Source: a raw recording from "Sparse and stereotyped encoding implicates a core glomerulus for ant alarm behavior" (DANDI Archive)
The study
The authors image odour-evoked calcium signals in the antennal lobe, the brain's first smell centre, of living clonal raider ants (Ooceraea biroi). They ask how alarm pheromones are represented across glomeruli and how alike this is between individuals.

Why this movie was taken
It is one of many recordings, each with one odour (alarm pheromone, general odorant or paraffin oil control). This one belongs to the general odorant set: 48% propionic acid, given from 2.3 to 7.3 s to a 60-day-old worker. Olfactory sensory neurons express GCaMP6s (brighter when calcium rises), imaged by two-photon in their axons. Right antennal lobe; up is lateral, right is anterior, though the picture may be rotated or mirrored. Left: fluorescence, dim planes brightened. Right: rise over the first two volumes, black 0% or less to white +208%; falls are not shown. Both are maximum projections of 8 of 33 planes (35-140 µm deep, 15 µm apart), so depth is lost and planes between are missing. 40 volumes, about 1.2 s apart, 0 to 47.18 s; 0.385 µm per pixel. Sideways movement was corrected per plane; depth drift was not, and tissue movement can cause speckle, patches or bright edges at right. Not chosen for its content; it may be uneventful.

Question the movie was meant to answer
Does calcium in the sensory axons change around the propionic acid stimulus, and if so where, when and for how long?

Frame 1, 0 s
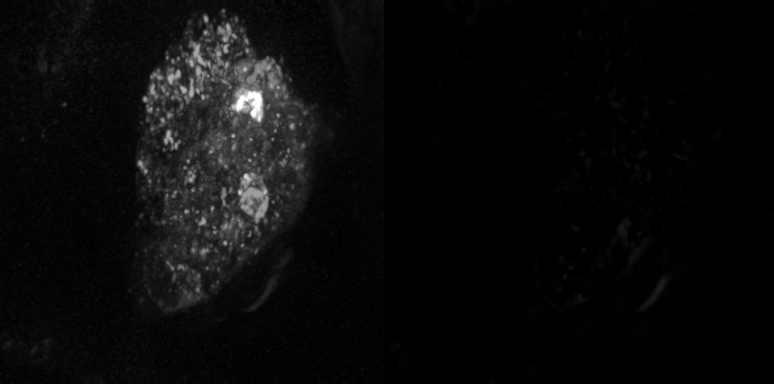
The antennal lobe is at rest, about two seconds before propionic acid arrives. Olfactory sensory neurons in the antenna send their axons here and sort them by receptor type into glomeruli, hundreds of them in this ant, where they synapse onto projection neurons and local interneurons. When an odorant opens receptor channels, spikes travel to the axon terminals and calcium enters. GCaMP6s then brightens, so a glomerulus that lights up reports sensory input, not the lobe's output. The experiment asks whether a short-chain acid drives a few glomeruli, many or none, and how long any response outlasts the 5-s pulse.

The sensory axons fill an elongated lobe with dim neuropil and many bright puncta, densest toward one end. The puncta may be axon varicosities or reporter-rich debris. Two compact regions, probably glomeruli, are much brighter than their neighbours, but resting brightness mixes reporter level, calcium and depth, so it does not show that they are active.

The rise map is nearly empty, as it must be while this volume helps define its own baseline. Its faint streaks, including a curved one matching a strand just outside the lobe, are more likely slight tissue movement than calcium entry.

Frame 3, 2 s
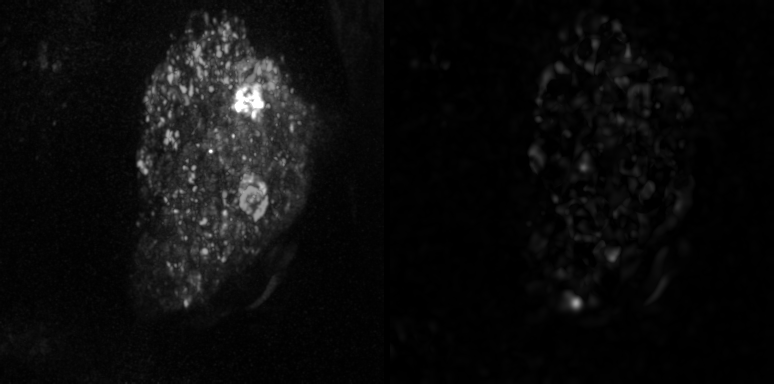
The antennal lobe shifts slightly just as the propionic acid pulse begins, and sensory input to a particular glomerulus cannot yet be separated from that movement. This is also the first volume outside the baseline pair, so some increase in the rise map is expected even without a response.

Weak rises form arcs, rims and specks throughout the lobe, and the non-glomerular strand outside it shows up again. Meanwhile the puncta rearrange at the densely speckled end, and the rounded outline at the opposite pole gives way to other structures. Axon terminals cannot regroup this fast, so the brain has probably moved in depth, perhaps through muscle contraction or haemolymph pumping. The brightest glomerulus had already changed shape at 1 s, before the odour.

The strongest rise is a compact spot at the pole farthest from the dense puncta. Early calcium entry there is possible, but a bright structure moving into the imaged plane would look the same. A rise that lasts and fills a glomerulus would favour calcium.

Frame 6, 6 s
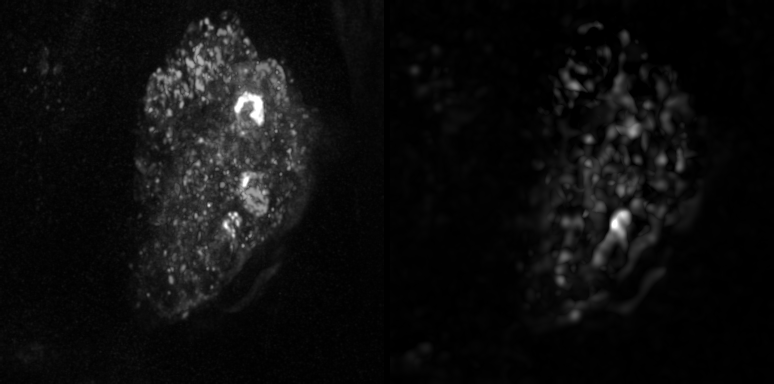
The antennal lobe moves abruptly in depth late in the pulse, and this masks any response to propionic acid. Through 4 s, about a second into the stimulus, the axons change little. At 5 s the brightest glomerulus begins to alter, and by 6 s it is an open ring, while the puncta have rearranged and the lobe's outline has changed. Rises now spread across most of the lobe and along the non-glomerular strand outside it, as expected when new tissue enters the imaged planes. The trigger is unknown; the ant may be reacting to the acid, but movement also preceded the odour.

The strongest rise coincides with a compact, granular cluster that has appeared beside the second bright glomerulus. Calcium entry into one glomerulus could contribute, but its sudden appearance amid the wider shift makes displacement more likely. The spot at the far pole had already weakened and spread by 4 s, so it gives little support for a sustained, odour-driven response.

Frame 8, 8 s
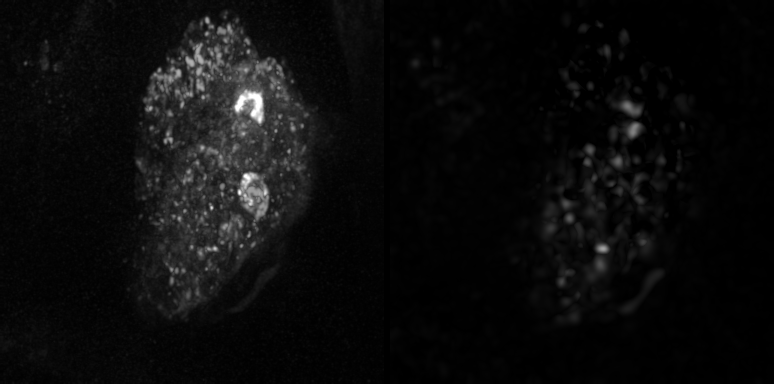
The antennal lobe partly moves back in depth as the propionic acid pulse ends at 7.3 s, and most of the apparent rise goes with it. The granular cluster beside the second bright glomerulus fades at 7 s and is gone by 8 s, while that glomerulus regains a fuller oval shape and the puncta rearrange again. Calcium clearance could dim a glomerulus after odour offset, but it would not reshape its neighbour or reorganise puncta. This strengthens the displacement reading.

One signal moves the other way. Between 7 and 8 s a rise appears within the open side of the brightest glomerulus, going from about 20% to 50% while the cluster is lost. In this preparation odour responses usually begin only after about 5 s, and the original analysis took their peak from volumes after odour offset (PMC11265976), so the timing suits sensory calcium entry. The glomerulus is still an open ring after the 6-s shift, so residual displacement remains possible. The small patch beside it, present since 6 s, behaves more like displaced tissue.

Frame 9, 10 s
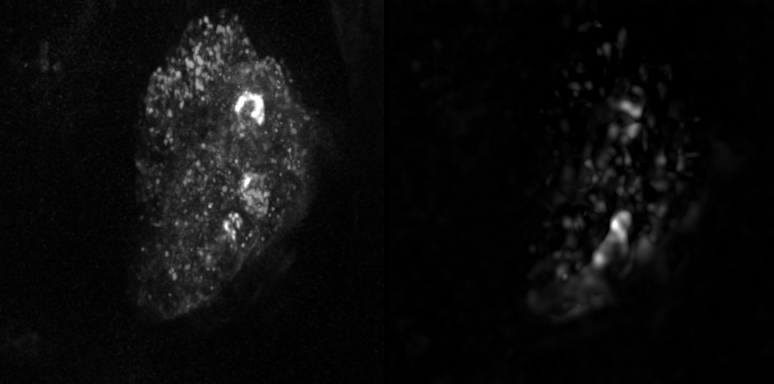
The antennal lobe shifts in depth again about 2.5 s after the propionic acid ended, bringing the granular cluster beside the second bright glomerulus back into the imaged planes. That glomerulus breaks up from a full oval into a bright edge and a granular remainder, and the strand outside the lobe weakens. Calcium entry into axon terminals could brighten the cluster, but it would not reshape a neighbour or change a non-glomerular strand. A signal that appears, vanishes and reappears within four seconds also suits tissue moving through the imaged planes better than one odour response.

The brightest glomerulus differs again. Its rise keeps the same place and shape and grows to about 75%, though the lobe has now moved back and out again. A second, hooked part begins to show along the ring. Growth in one direction through both movements fits slow calcium entry into these axon terminals better than the excursions themselves, although a slow sinking of the glomerulus could look alike. A diffuse rise over the pole farthest from the dense puncta coincides with the shift, so movement is its likelier cause.

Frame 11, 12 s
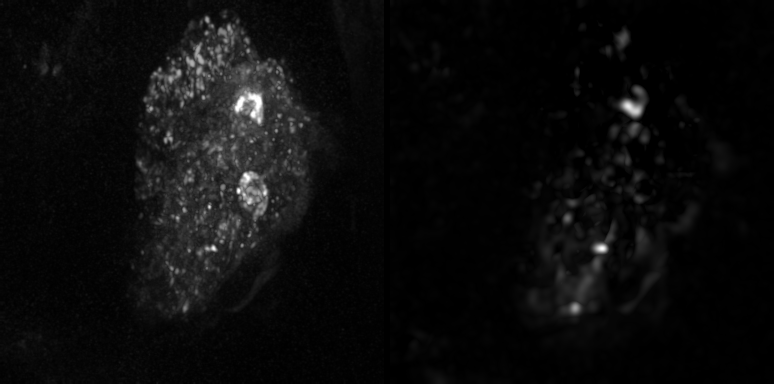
The antennal lobe drifts back toward its earlier depth over about two seconds, and the apparent activity beside the second bright glomerulus disappears with it. The granular cluster fades at 11 s and is gone by 12 s, as that glomerulus regains its oval and the non-glomerular strand outside the lobe reappears. This is the second out-and-back excursion, after those at 6 and 8 s. Such repetition suits recurrent body movement, perhaps muscle contraction or haemolymph pumping, better than calcium decay after one odour pulse.

The brightest glomerulus instead goes on brightening in the rise map, from about 75% to nearly 120%, as a compact spot inside its open side and a fainter hook along the ring. It climbs whether the lobe moves out or back, so slow sensory calcium entry is now the better reading. Another propionic acid trial in this ant supports this, with a rise in the same glomerulus that also starts near 6-7 s and keeps growing. The bright ring itself does not brighten, so the responding terminals probably lie at another depth, or in a neighbour overlapping it, and slow displacement is not excluded.

Two other compact rises, near the cluster's former place and at the far pole, coincide with much smaller bright puncta and probably mark puncta moved into view.

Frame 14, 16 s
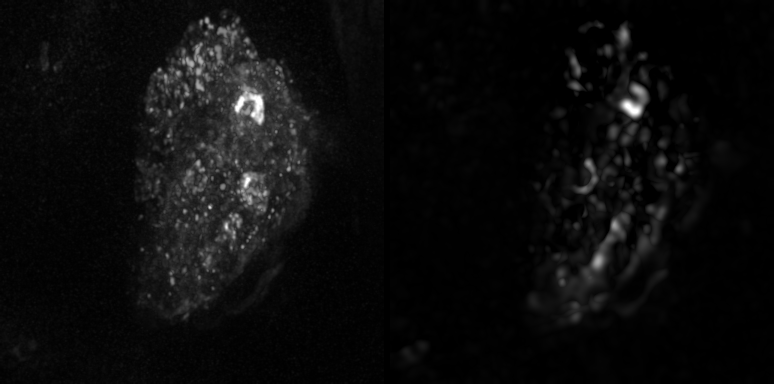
The antennal lobe holds nearly still until about 15 s, then shifts in depth again, nearly nine seconds after the propionic acid ended. By 16 s the second bright glomerulus has broken into a bright edge and a granular remainder, and the granular cluster is back beside it, much as at 10 s. This third appearance again points to recurrent movement rather than odour-driven calcium entry.

The compact rise near the cluster's place weakens at 15 s and is lost at 16 s, replaced by a band running from the cluster toward the far pole. Elsewhere an arc strengthens along the side of a rounded area without filling it, as expected when a glomerular border is displaced.

The brightest glomerulus climbs further while the lobe is steady, to about 150% by 15 s, and scarcely changes in the shift at 16 s. This is a smooth approach to a plateau, probably sensory calcium. GCaMP6s usually decays within a few seconds, so the axons would have to keep firing, the acid linger on the antenna, or calcium clear slowly. Fly sensory axons can also respond beyond the odour (PMC5960692). Slow uneven displacement remains the main alternative.

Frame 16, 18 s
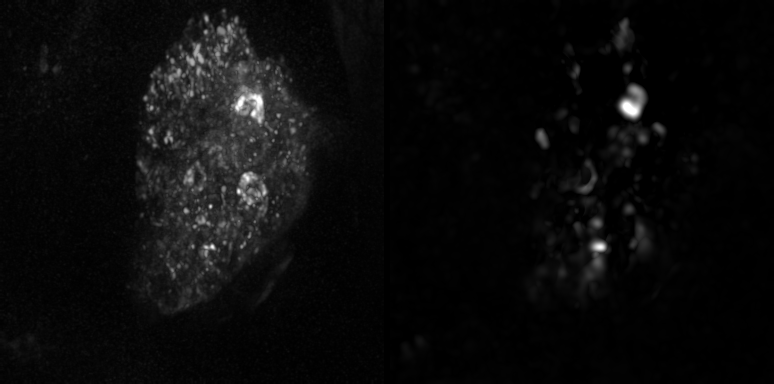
The antennal lobe returns toward its earlier depth over about two seconds, ending a third out-and-back excursion more than ten seconds after the propionic acid ended. The second bright glomerulus is still fragmentary at 17 s but regains a complete granular oval by 18 s, while the granular cluster beside it disappears. The broad band of apparent rise breaks up, leaving a compact spot over a few bright puncta, much as after the second excursion. A similar small rise appears near the lobe's edge, where puncta have also come into view, so displaced puncta explain both better than fresh calcium entry.

The excursions, beginning near 6, 10 and 16 s, are unevenly spaced. Intermittent muscle contraction probably fits this better than steady pumping, although one volume every 1.2 s could disguise a faster rhythm.

The brightest glomerulus reaches a plateau of about 165% at 17-18 s, ten seconds after the pulse, and its spot and hook keep their shape as the cluster vanishes. A slow, probably odour-driven calcium rise remains the best reading. The arc on one side of a small ringed structure persists weakly; slow displacement or calcium could explain it.

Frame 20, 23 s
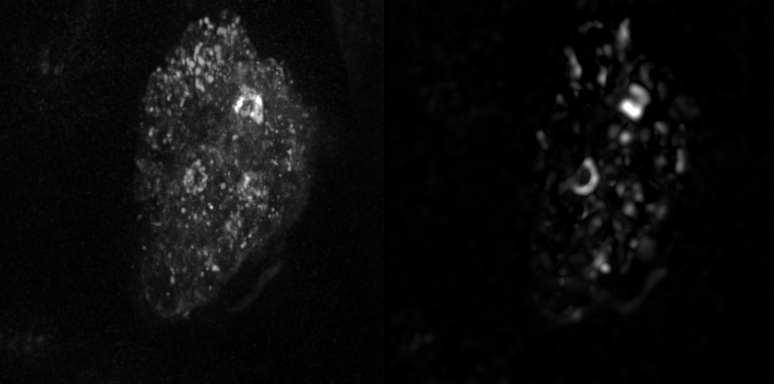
The antennal lobe wavers slightly until 22 s, then shifts in depth by 23 s, about 16 s after the propionic acid ended. The second bright glomerulus again breaks from an oval into fragments, puncta rearrange, and small rises scatter across the lobe and along the outside strand. Movement explains these simultaneous changes better than delayed calcium entry. The strong compact rise beside the second glomerulus does not return, so this displacement probably differs in extent or direction from the earlier ones.

The small ringed structure shows a fuller granular ring, and its arc strengthens around a dark centre. The arc had already been growing from 18 to 22 s, so slow drift probably adds to the shift, although some calcium entry cannot be excluded.

The brightest glomerulus holds its plateau near 160% from 18 to 23 s, in the same place and shape. The lobe as a whole has meanwhile dimmed by about one sixth since 5 s. The rise map cannot show such a fall; lower resting calcium or dimmer tissue moving into the planes could each cause it.

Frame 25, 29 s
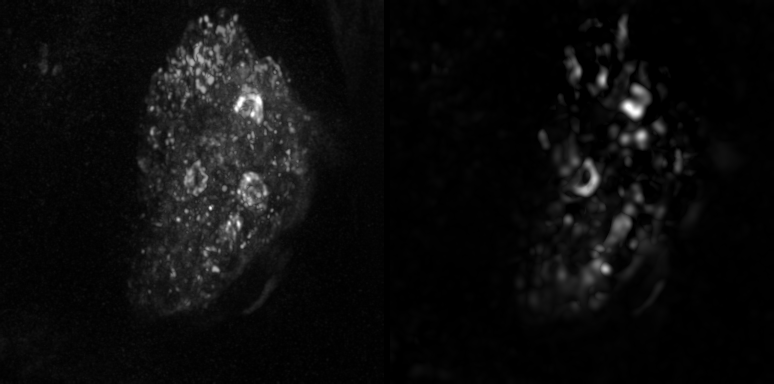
The antennal lobe settles slowly from the shift at 23 s, with its parts recovering at different times. The second bright glomerulus is still fragmentary at 24 s, starts to re-form at 25 s and is a full granular oval by 28 s, roughly five seconds instead of about two. This looks more like gradual relaxation of the tissue than another quick twitch.

A granular cluster beside it brightens at 25 s, weakens, then brightens again at 29 s while the oval stays whole. Before, such a cluster came with the oval's break-up, so the two no longer move as one. Spontaneous axonal calcium is possible, but the outside strand also changes at 29 s, which favours uneven displacement.

A diffuse rise settles over the far pole from 24 s as its rounded outline fades, probably also displacement. The small ring's arc weakens slightly. The brightest glomerulus stays near its plateau, slipping only to about 150%, almost 22 s after the odour. If this is the acid response it now greatly outlasts the pulse; nothing else in the lobe looks like propionic acid input.

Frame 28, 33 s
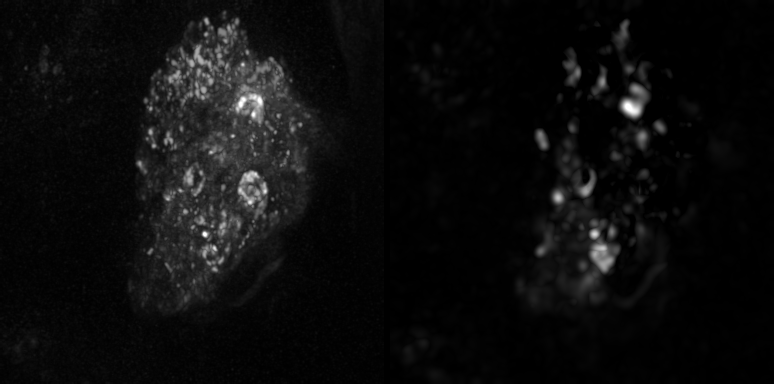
The antennal lobe shifts in depth again, gently at first and then sharply between 31 and 33 s, about 25 s after the propionic acid ended. The second bright glomerulus briefly looks patchier at 30 s, then fills out to a complete oval by 33 s, while the granular cluster beside it fades at 31 s and is lost.

A small granular ring, possibly another glomerulus, appears closer to the far pole by 33 s, and a compact rise covers much of it. This comes nearer to a glomerulus-filling signal than the earlier arcs, so late spontaneous calcium entry is possible. But the structure itself is newly visible, puncta around it have rearranged and the outside strand has moved, so displacement is likelier; persistence through the next shift would argue otherwise.

The arc on the first small ringed structure shrinks in the same step, supporting its link to movement. The brightest glomerulus passes through this sharp shift almost unchanged, near 145%, while smaller rises around it weaken. That independence from movement again suits a lasting calcium signal there.

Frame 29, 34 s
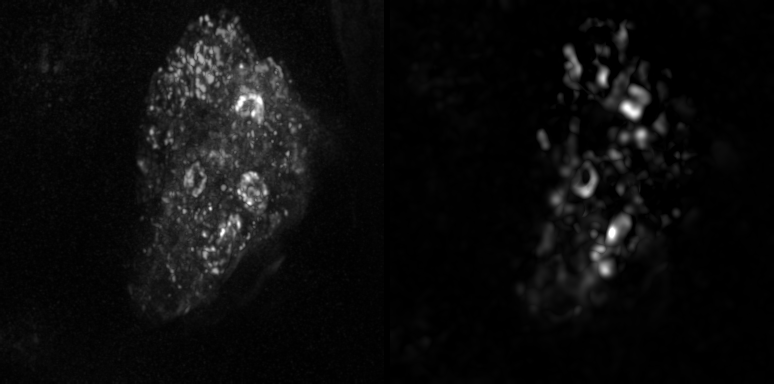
The antennal lobe shifts in depth again within one volume, about 27 s after the propionic acid ended, and the late candidate for spontaneous calcium entry does not hold up. The small granular ring near the far pole loses its outline, and the rise that covered much of it shrinks to a few compact spots. Calcium clearance could dim that glomerulus, but the outside strand fades in the same step and puncta rearrange across the lobe, so displacement explains the loss better.

The granular cluster beside the second bright glomerulus returns with a strong elongated rise, while that glomerulus stays whole but becomes rounder. This resembles 29 s more than the earlier excursions that broke the oval apart, so the lobe probably deforms in more than one way.

The first small ringed structure's arc extends almost around its border, again leaving the centre dark. The brightest glomerulus keeps its partial rise, little changed.

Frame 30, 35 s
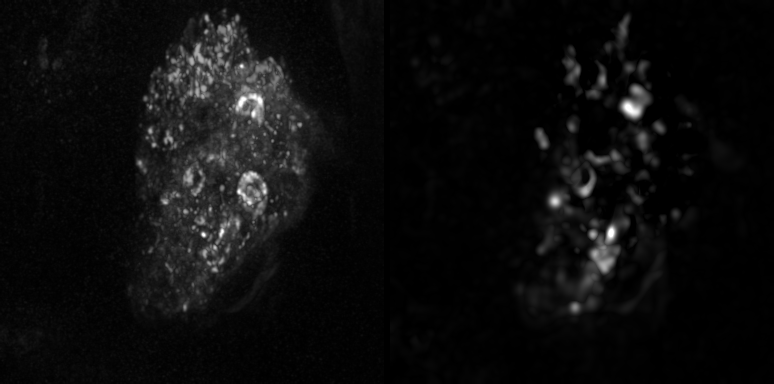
The antennal lobe moves part of the way back toward its 33 s depth within one volume, about 28 s after the propionic acid ended. The outside strand reappears and the second bright glomerulus returns from round to an oval ring. In the same step, the elongated rise over the granular cluster beside it shrinks to a compact spot, as expected if most of that cluster has left the imaged planes.

The small granular ring near the far pole partly re-forms, and a patch of rise covers it again. Its signal has now appeared, broken up and partly returned in step with the outside strand, which has no glomerular input, so displacement explains it better than repeated spontaneous firing. New compact rises near the lobe's edge and at the far pole each coincide with puncta, and probably mark puncta carried into view.

The first small ringed structure's arc retreats to one side. The brightest glomerulus keeps its rise near 145%, unmoved by shifts that change everything around it. A slow, probably odour-driven signal there remains the exception; the other changes point to displacement.

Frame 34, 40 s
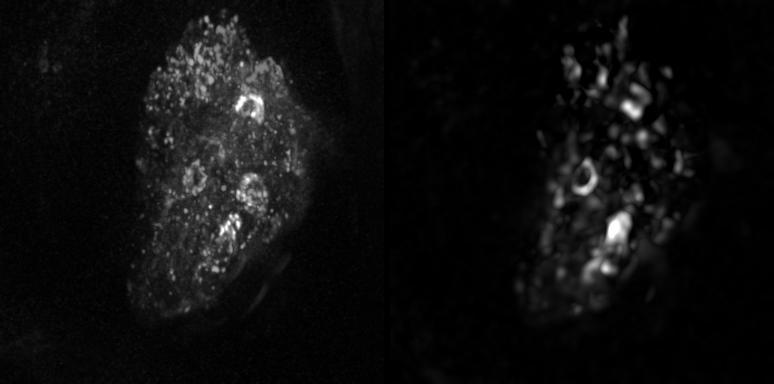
The antennal lobe stays fairly steady until 39 s, then shifts sharply in depth by 40 s, about 33 s after the propionic acid ended. The second bright glomerulus becomes more fragmentary, the small granular ring near the far pole loses its outline, and the first small ringed structure's arc closes into a nearly complete ring around a dark centre. Simultaneous changes in form again favour displacement.

The granular cluster beside the second glomerulus behaves differently at first. Its rise dips at 36 s, grows at 38 and 39 s while that oval stays whole, then becomes broad and strong with the shift. Spontaneous calcium entry could contribute to the slow build-up, but the outside strand also moves during it, so creeping displacement is likelier.

The brightest glomerulus keeps the compact spot and hooked band it has had since about 10 s. The gap between them deepens a little with this shift, so movement does modulate the signal, but its strength declines only slowly, to about 130%. Gradual calcium decay would do this; a signal made by the shifts themselves should have jumped with them, as the cluster's did.

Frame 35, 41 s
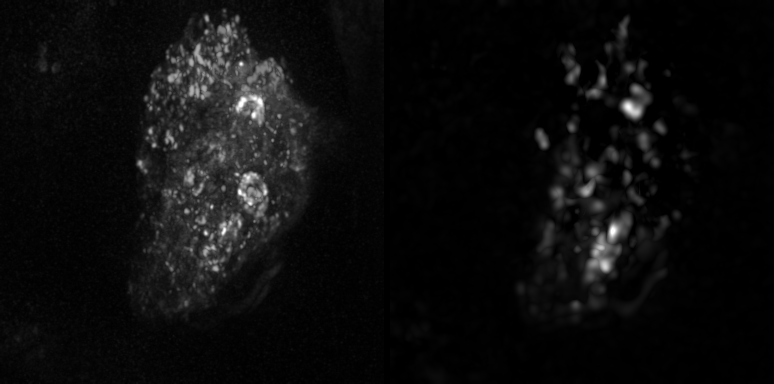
The antennal lobe moves back in depth within one volume, about 34 s after the propionic acid ended, and takes up an arrangement much like those at 33 and 35 s. The second bright glomerulus is a complete oval again, while the granular cluster beside it dims and its broad rise shrinks to a compact spot. The small granular ring nearer the far pole partly re-forms under a patchy rise, as the outside strand becomes clearer. The cluster and this ring have traded places in this way before, so they probably lie at different depths and pass through the imaged planes in turn; alternating spontaneous firing of two glomeruli is less likely.

The first small ringed structure loses its outline, leaving only a crescent of rise. Calcium decay could dim it, but would not dissolve its border.

The brightest glomerulus hardly changes in this return, keeping its spot and hook at about 125%. Its slow fall continues at the same pace whichever way the lobe moves, as a decaying calcium signal would.

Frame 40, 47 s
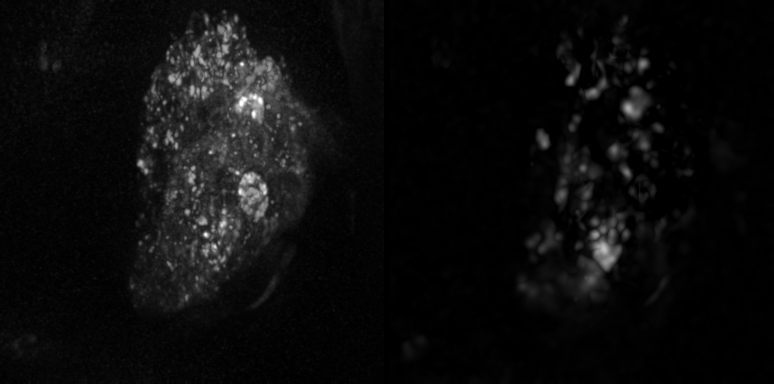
The antennal lobe drifts gradually in depth rather than snapping back, and the recording ends about 40 s after the propionic acid with one slow signal fading. The brightest glomerulus falls from about 110% at 44 s to 75% at 47 s, less than half its plateau, while its spot and hook keep their places. A rise that began around odour offset, took about ten seconds to grow and then decayed over tens of seconds is probably a propionic acid response of these sensory axons. Published imaging in this species likewise found a glomerulus activated by propionic acid at this age (PMC11265976), though I cannot say it is the same one. Slow displacement that happens to reverse remains possible.

Elsewhere, the compact spot over the granular cluster weakens from 44 s, while the wedge-shaped rise nearer the far pole persists without growing. The second bright glomerulus fills out to a complete oval, the outside strand changes and puncta keep rearranging beneath the wedge, so changing depth probably explains this gradual exchange. Recurrent movement began before the pulse ended, so other small or brief responses could have been masked.

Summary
Olfactory sensory neurons carry odour signals from the antenna to glomeruli in the antennal lobe, where calcium entering their axon terminals brightens GCaMP6s. At rest (0 s), two glomeruli and many puncta stand out against dim neuropil. The lobe had already moved slightly by 2 s, and little changed through 4 s. Larger depth excursions began near 6, 10 and 16 s, followed by a shift at 23 s that relaxed over roughly five seconds, more between 31 and 35 s and at 40-41 s, and slow drift until 47 s. With these shifts the second bright glomerulus changed form, a granular cluster beside it came and went, ring-shaped structures appeared or faded, and a non-glomerular strand outside the lobe changed too, so most apparent rises probably reflect displacement. The brightest glomerulus is the exception. A rise within its open side appeared at 8 s, grew smoothly to about 165% by 17-19 s and fell slowly to about 75% at 47 s, in one place and shape through every excursion. This is probably a slow response to the acid.

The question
Probably yes, in one place. The rise lies at the brightest glomerulus, in a patch of about 40 square micrometres, becomes clear between 7 and 8 s (about 5-6 s after odour onset), takes some ten seconds to plateau, and outlasts the recording. Three things favour calcium: its course is far smoother than that of the cluster, which jumped with each shift; another propionic acid trial in this ant shows a rise in the same glomerulus from about 6-7 s; and recordings of two other ants given the acid show a slow compact rise in a similar part of the lobe. Published work in this species reports a glomerulus activated by propionic acid in 60-day-old ants (PMC11265976). Against it, the bright ring itself dims, so the source may be another depth or an overlapping neighbour, and slow displacement is not excluded. I compared no paraffin oil trial. Elsewhere no response can be assigned: the cluster's rise vanished at 8 s and returned at 10 s with movement. Small, brief or between-plane responses could have been missed.

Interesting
1. The probable response far outlasts the 5-s pulse. Lingering acid, prolonged firing or slow calcium clearance could each explain this; fly sensory axons also show responses that outlast an odour (PMC5960692). I am fairly confident of the time course, not of its cause. Measuring the acid at the antenna and recording spikes from the sensory neurons would separate these.

2. The lobe moves recurrently and at uneven intervals. Muscle contraction is a plausible cause, haemolymph pumping less so. I am confident of the movement but not its cause, nor whether the acid provoked the excursion at 6 s. Filming the ant during acid and paraffin oil trials, with a calcium-insensitive marker and faster volumes, would test this.

3. The lobe's fluorescence fell by about one sixth between 5 and 23 s and largely recovered by 44 s, a change the rise map cannot show. Lower resting calcium or displacement could cause it. The recovery argues against simple bleaching; the same calcium-insensitive marker would decide.

4. Several probable glomeruli look like rings with dark centres (23 and 34 s). Sensory axons may end mainly in an outer shell, as reported for basiconic sensilla in honeybees (PMC4148592). I am moderately sure of the shape, less of its meaning, because a projection of sparse planes can mislead. Dense stacks with synaptic and projection-neuron labels would test it.

